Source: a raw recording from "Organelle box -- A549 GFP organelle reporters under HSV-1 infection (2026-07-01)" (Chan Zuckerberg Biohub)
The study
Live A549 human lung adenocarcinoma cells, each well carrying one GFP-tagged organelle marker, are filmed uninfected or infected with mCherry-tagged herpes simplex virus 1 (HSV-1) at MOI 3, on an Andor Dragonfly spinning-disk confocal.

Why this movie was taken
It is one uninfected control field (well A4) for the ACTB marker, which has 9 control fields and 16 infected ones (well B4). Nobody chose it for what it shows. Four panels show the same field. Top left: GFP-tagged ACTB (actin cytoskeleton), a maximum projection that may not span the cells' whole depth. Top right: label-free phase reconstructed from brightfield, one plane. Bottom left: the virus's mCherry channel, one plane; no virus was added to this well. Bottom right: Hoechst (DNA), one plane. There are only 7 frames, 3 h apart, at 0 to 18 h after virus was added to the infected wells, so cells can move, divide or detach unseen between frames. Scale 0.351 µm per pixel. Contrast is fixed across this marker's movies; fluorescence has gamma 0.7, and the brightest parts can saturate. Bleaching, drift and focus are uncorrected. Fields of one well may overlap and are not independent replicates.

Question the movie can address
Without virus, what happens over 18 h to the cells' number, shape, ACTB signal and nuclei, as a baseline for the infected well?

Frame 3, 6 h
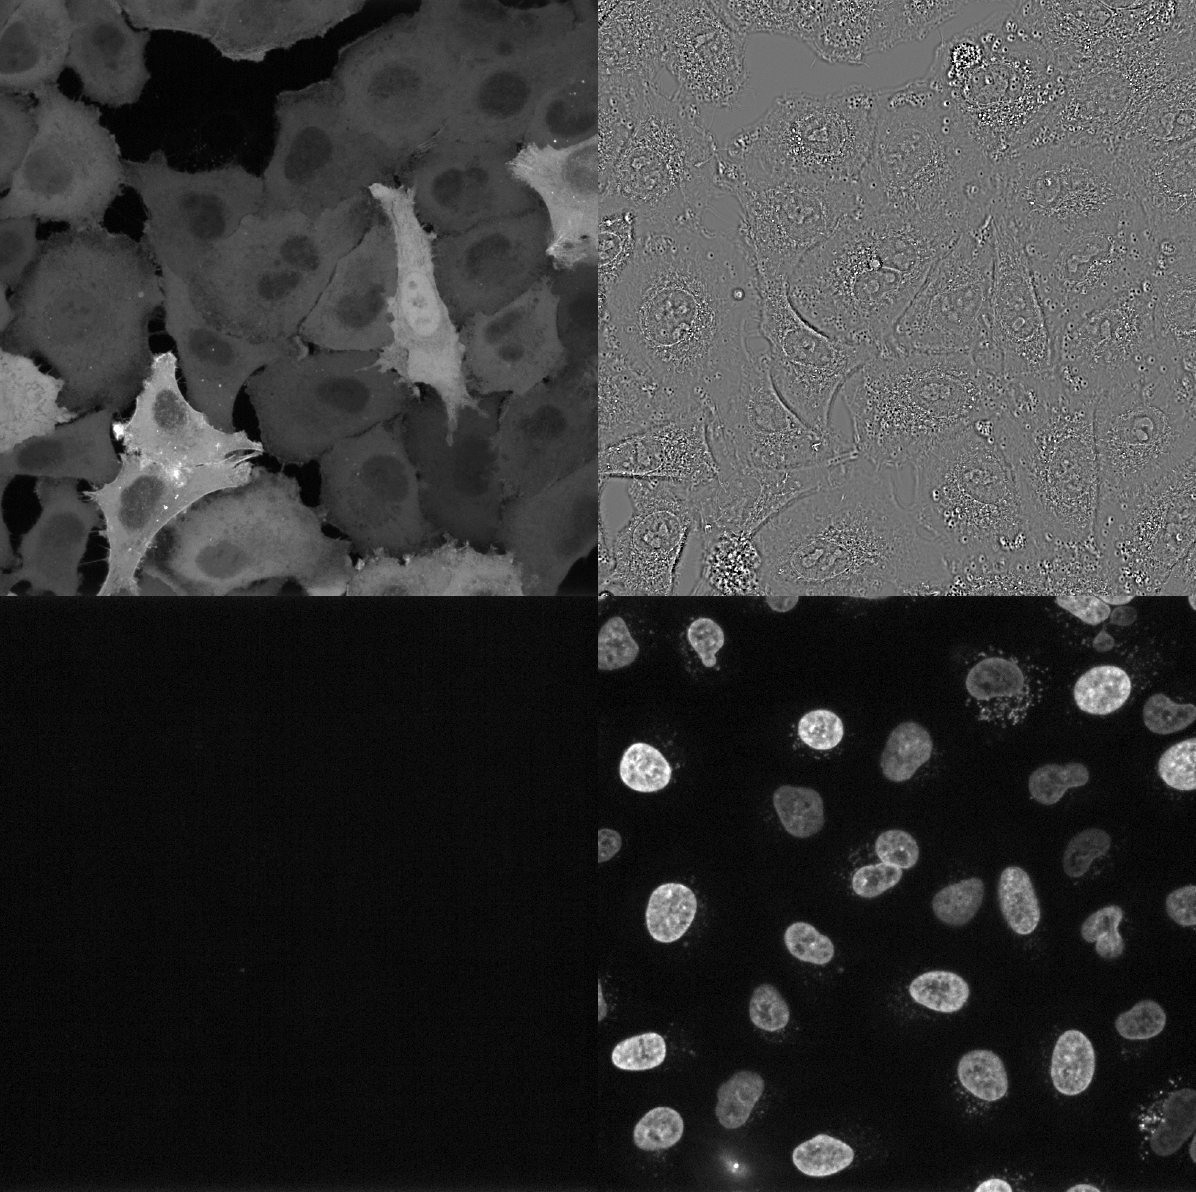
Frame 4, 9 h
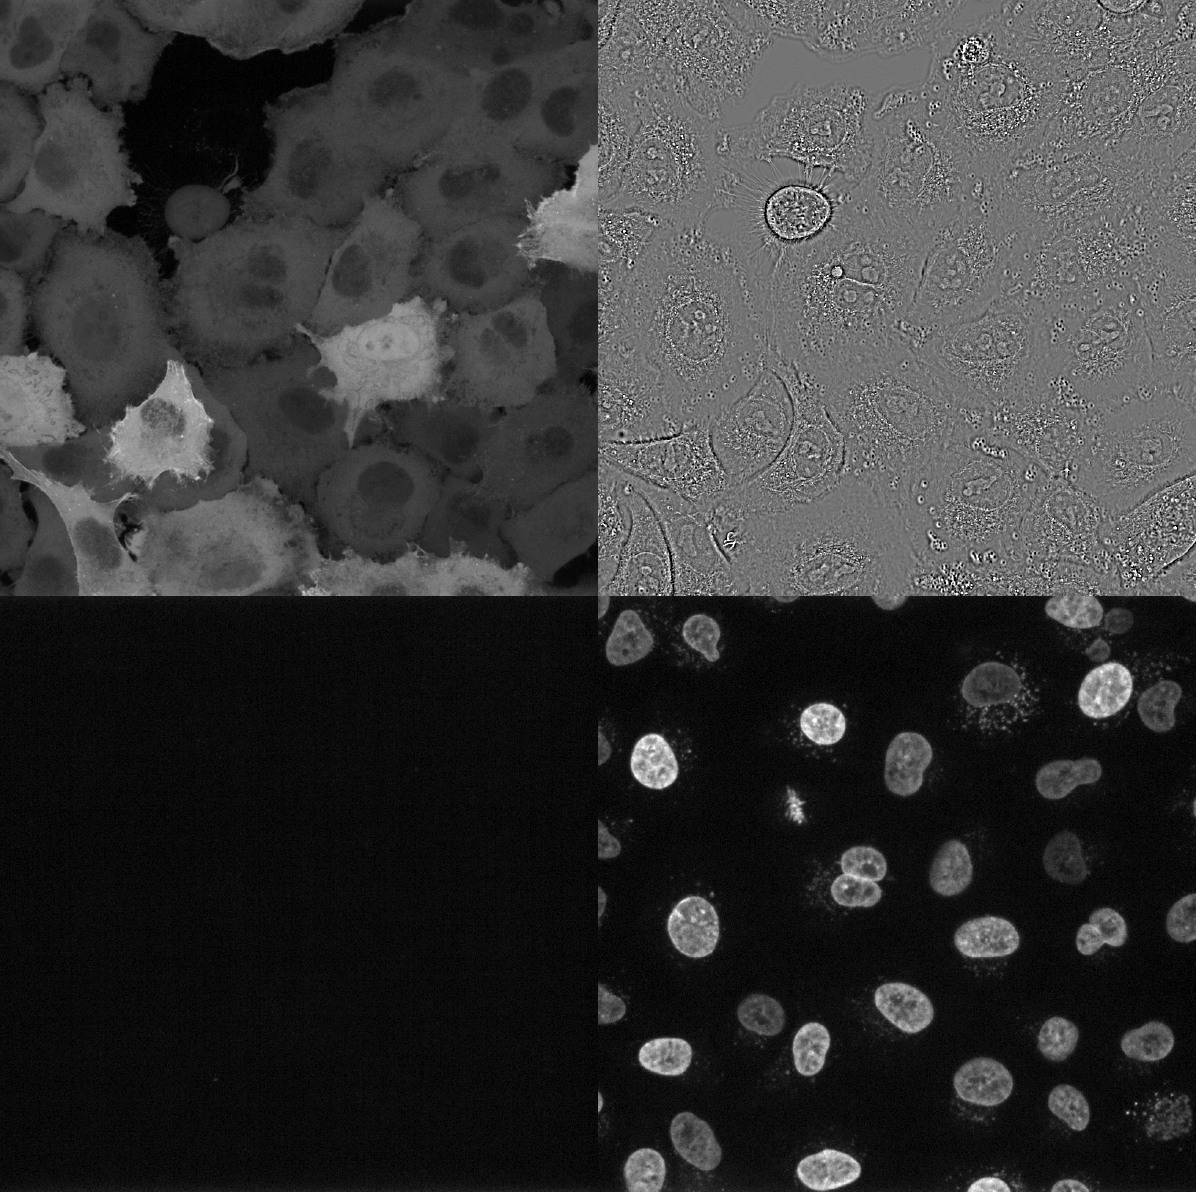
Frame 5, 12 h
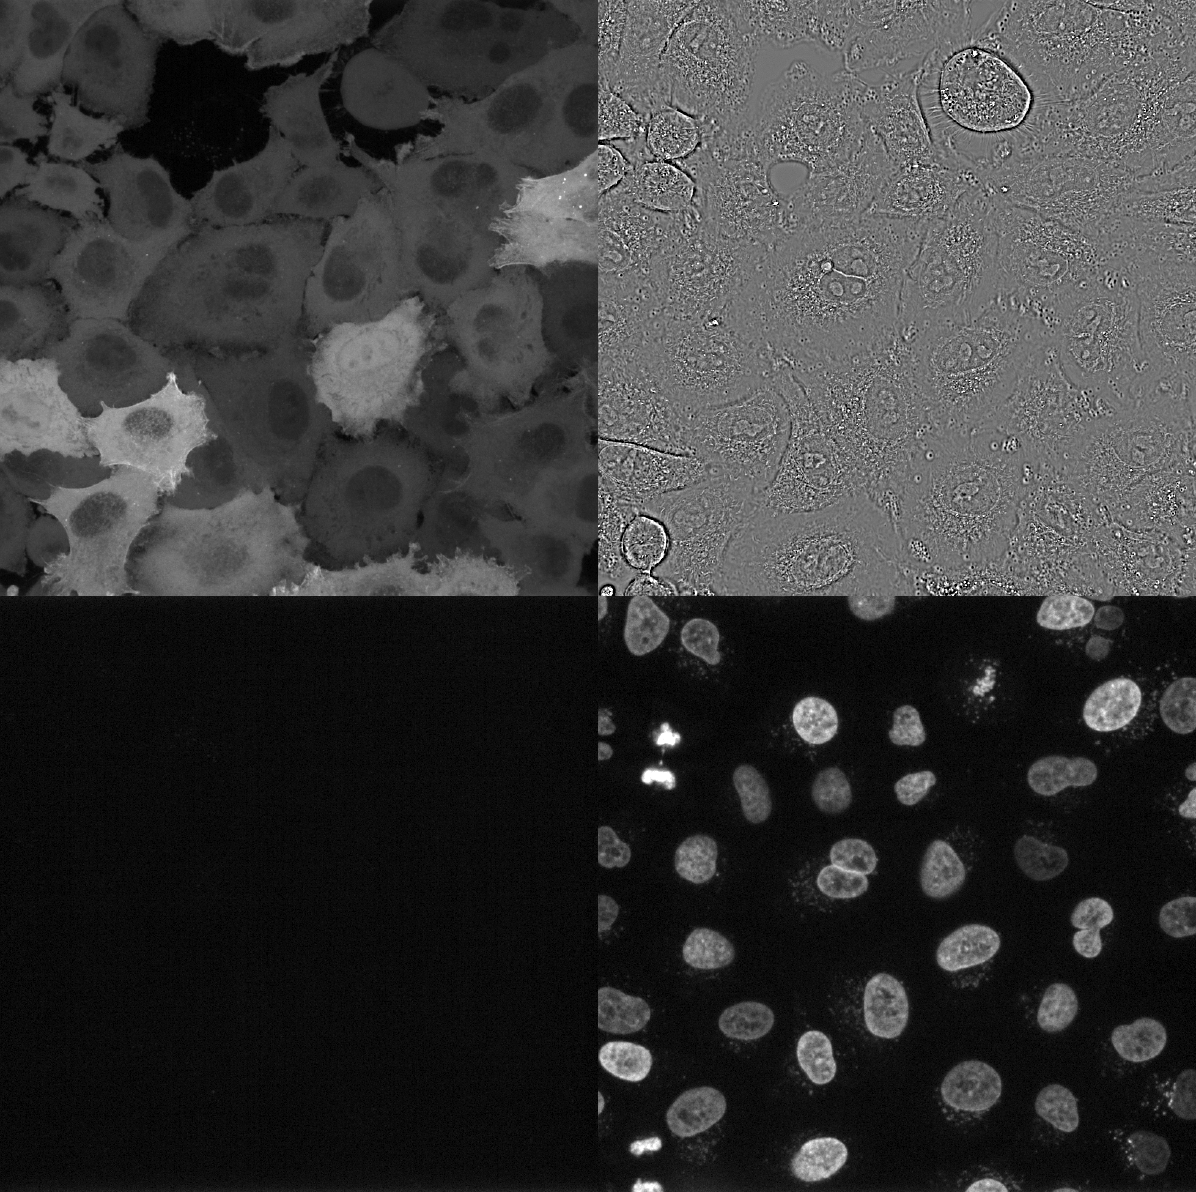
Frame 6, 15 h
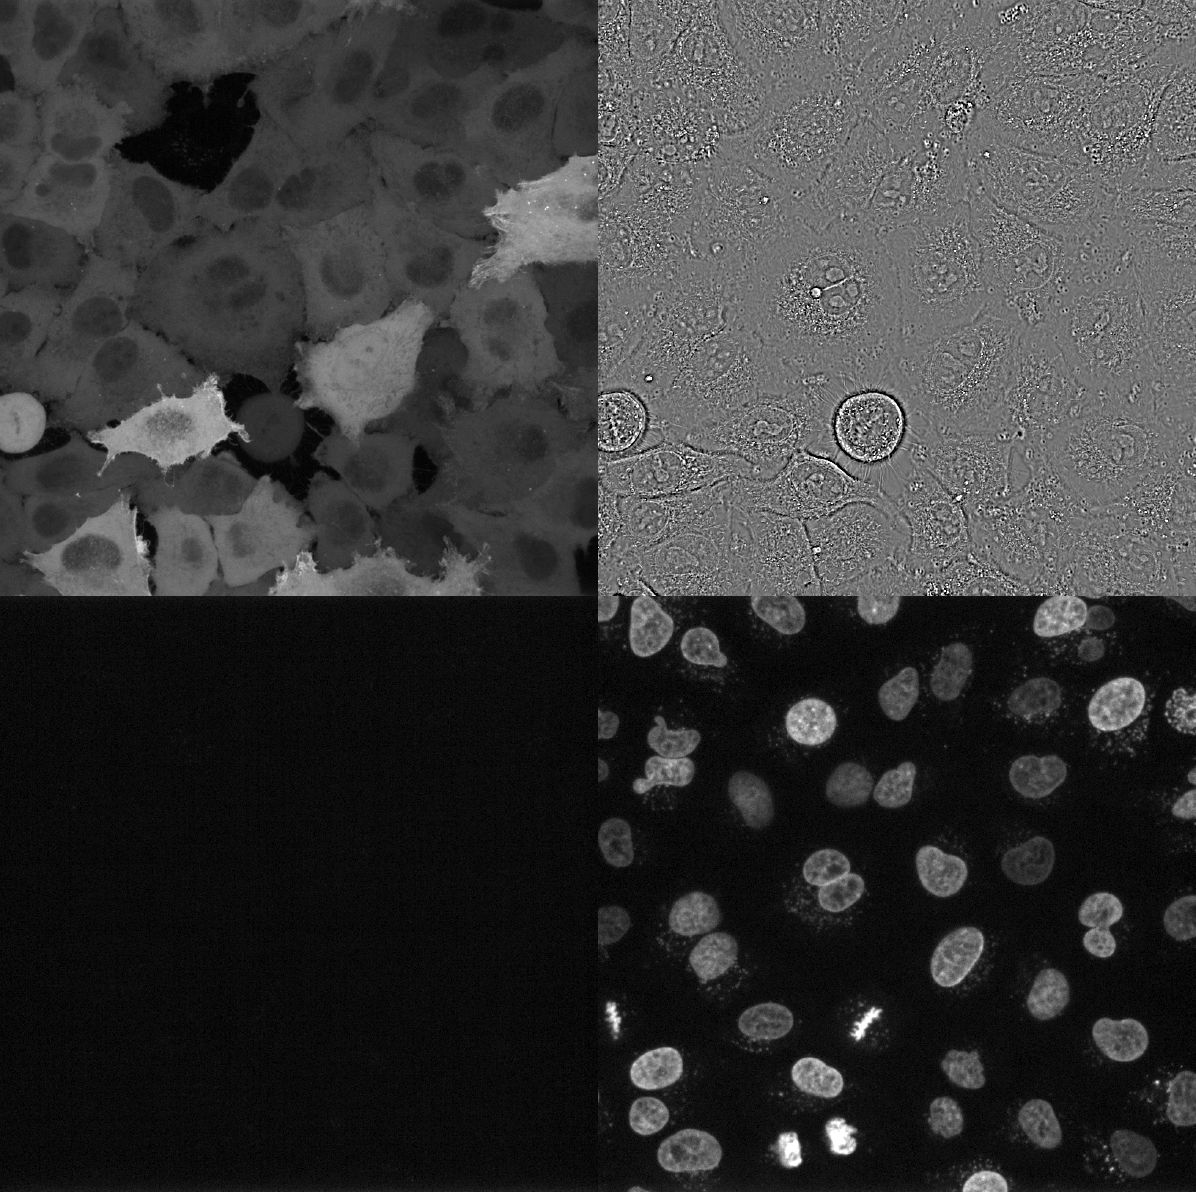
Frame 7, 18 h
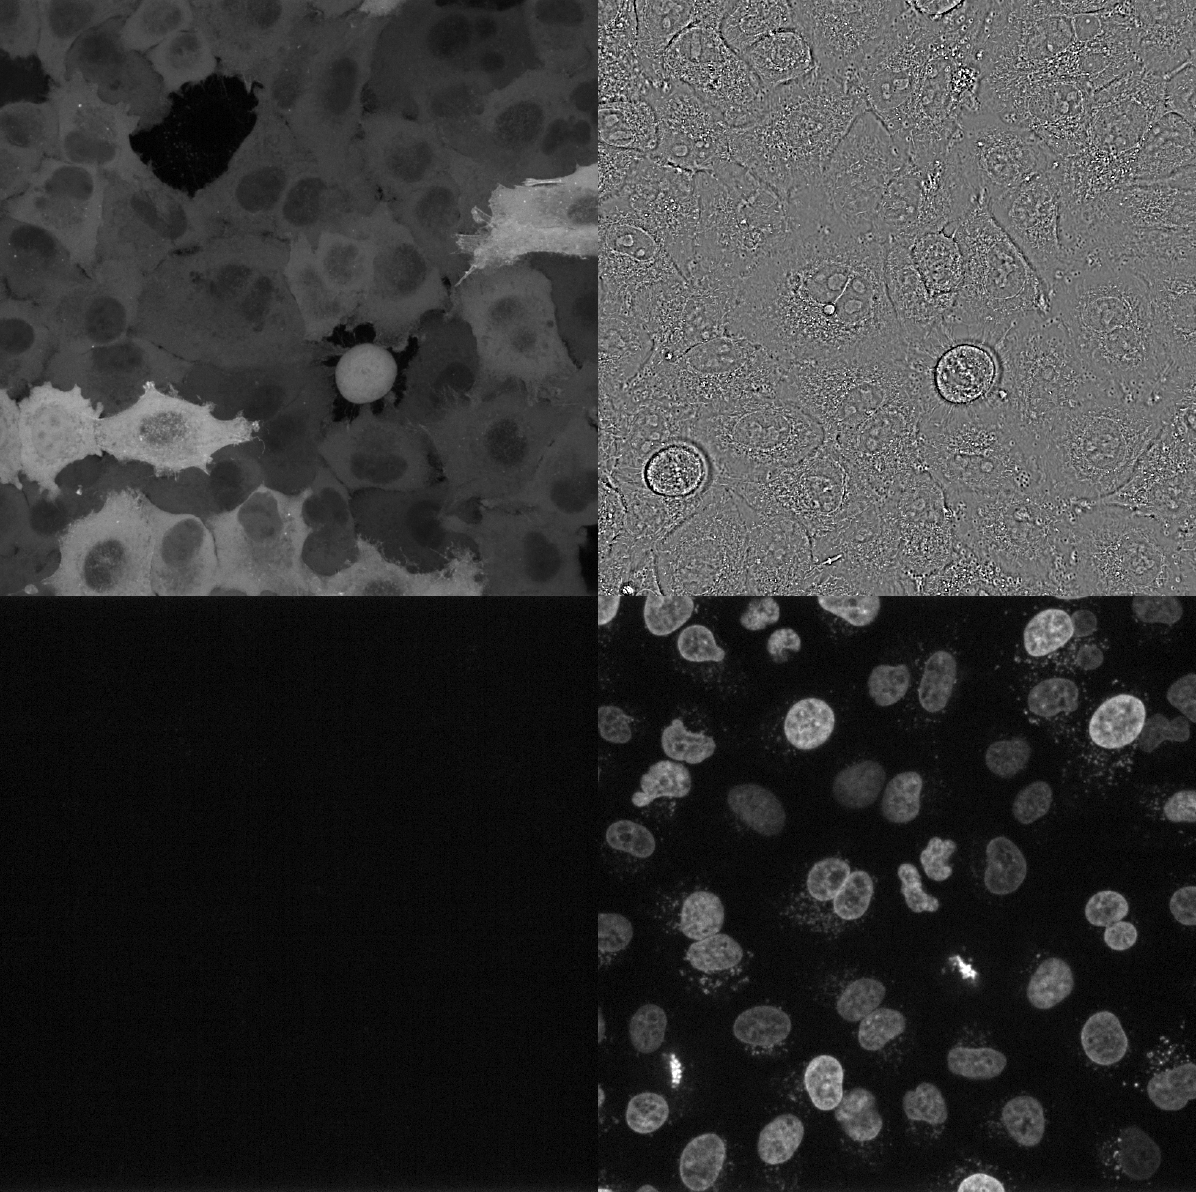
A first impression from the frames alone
Sister nuclei move back together after division and end up touching, a candidate new binucleate cell. Frames: one large nucleus persists from 0 to 9 h and is replaced at 12 h by two well-separated smaller nuclei. At 15 h two nuclei in this place lie much closer, and at 18 h they abut, with a shared halo of Hoechst puncta. Known: a furrow can regress hours after it forms, especially around trapped chromatin, leaving two nuclei in one cell. Inference: this may be failed abscission caught in progress, giving an origin for the joined nuclei already present at 0 h. Alternatives are two separate daughters crowded together, or an identity swap in the 3 h gaps.

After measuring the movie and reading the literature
Sister nuclei meet again, probably in two cells
After one uninfected lung cancer cell divided, its two daughter nuclei moved back until they touched, but a clear border at 12 h and a bright actin line still between them at 18 h suggest two neighbouring cells, though this film cannot rule out one cell with two nuclei.

First, what is missing: no membrane or midbody marker was imaged, frames are 3 h apart, and the one quantitative test for a border extending past the nuclei at 18 h came out negative. The conclusion is therefore a preference, not proof, for one event.

When an attached epithelial cell divides, its daughters flatten side by side and often stay neighbours. The first reader saw two sister nuclei come back together in this uninfected field and proposed a failing division that makes a cell with two nuclei.

The movement is real. A single large nucleus persists to 9 h. At 12 h two equal nuclei stand in its place, together carrying 91% of its single-plane Hoechst signal, so they are very likely sisters, although mitosis fell between frames. They are 32.0 µm apart at 12 h and 16.0 and 16.3 µm at 15 and 18 h, with no measurable gap. Most of the approach is the upper nucleus travelling about 20 µm. Why it moves is untested.

Failure is not supported. At 12 h a seam crosses the whole neck between the daughters, and no DNA bridge rises above background. At 15 h a cleft enters between the nuclei from one side; at 18 h a bright ACTB ridge fills the contact and ends in a dot and a short line. Its contrast, 0.34 at 18 h, is above all 15 frames of five binucleate-looking pairs (0.07-0.21), and 0.22 at 15 h is only just above them; other sister pairs give 0.10-0.26. Several measures speak less clearly. The flank paths at 18 h fall within the controls, the median interface signal overlaps one control, ridge contrast depends on how close the nuclei are, and one pair of unknown status scores 0.39. The GFP panel is a maximum projection and Hoechst a single plane, so overlapping lamellae could make or strengthen a ridge, and nuclei that touch in this plane may lie apart in depth. I put two separate cells at about 80% and furrow regression at about 12%.

Contact between nuclei is in any case poor evidence of binucleation here: 30-48% of nuclei touch another by 18 h in four uninfected fields (upper-end counts). Among five sister pairs followed for three frames or more (besides one in near-contact from anaphase), two re-approached, one stayed close and two moved apart. All come from one well.

The record does not discuss this and has no paper. The nearest paper opened reports that most mitotic sisters remain neighbours while their nuclei move after cytokinesis; furrow regression around trapped chromatin is also known. What remains is one ordinary example and a caution: in the fields examined, touching nuclei alone should not be scored as binucleate cells.

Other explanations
1) Furrow regression giving a new binucleate cell (about 12%). For: nuclei in contact for two frames, the continuous border seen at 12 h cannot be traced by measurement on both flanks at 15 or 18 h, 3 h sampling. Against: bright ridge at 18 h above all 15 binucleate-looking frames, cleft at 15 h, no visible DNA bridge. 2) Daughters separate but still joined by an unresolved midbody that might fail later: not testable; the film ends at 18 h. 3) Identity swap or non-sisters (about 3%): against are equal sizes, DNA balance, isolation of the mother nucleus and the same territory split by a seam. 4) The ridge is cytoplasm squeezed between two dark nuclei or stacked lamellae in the GFP maximum projection: controls show a weaker ridge, so this explains part of it; the 18 h ridge exceeds surrounding cytoplasm, which squeezing alone would not give, but overlap in depth could. 5) Saturation: none in these nuclei from 12 h.

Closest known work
PMC5702049 (opened at passages): nearest known. In intestinal organoids 70% of mitotic sisters remain neighbours and 30% separate, and daughter nuclei move after cytokinesis. Same: sisters often stay adjacent while nuclei are repositioned. Different: 3D tissue, no nuclei re-contacting across a border in a flat culture. PMC8699595 (opened at passages): review; unresolved chromatin bridges can lead to furrow regression and tetraploid cells, the reader's mechanism, with neither bridge nor regression shown here. PMC2893098 (opened at passages): centrioles in HeLa and MCF 10A daughters often move along the nuclear envelope toward the intercellular bridge; about centrioles, not nuclei. PMC5192180 (not opened; abstract): abscission checkpoint failure gives a binucleate outcome. Left as new: only one more example, in A549, of sister nuclei re-meeting; not a new principle.

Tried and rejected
Phase boundary at 12-18 h: too textured to decide. Flank-seam path at 18 h: run on the second check and negative, so the earlier wording of a continuous border at 18 h was withdrawn. Centre-to-centre GFP profile: controls also show a ridge, so not used alone. A third main-movie pair at 18 h was dropped because a bright neighbour contaminates its interface. One control frame could not be split by segmentation. Touching nuclei at 18 h: 16 of 53, 24 of 50, 16 of 50 and 17 of 51 in four uninfected fields; lobed nuclei may be split, so these are upper-end counts. Hoechst puncta as proof of shared cytoplasm: rejected. Lineages and controls were hand-picked; control pairs are called binucleate by appearance only.

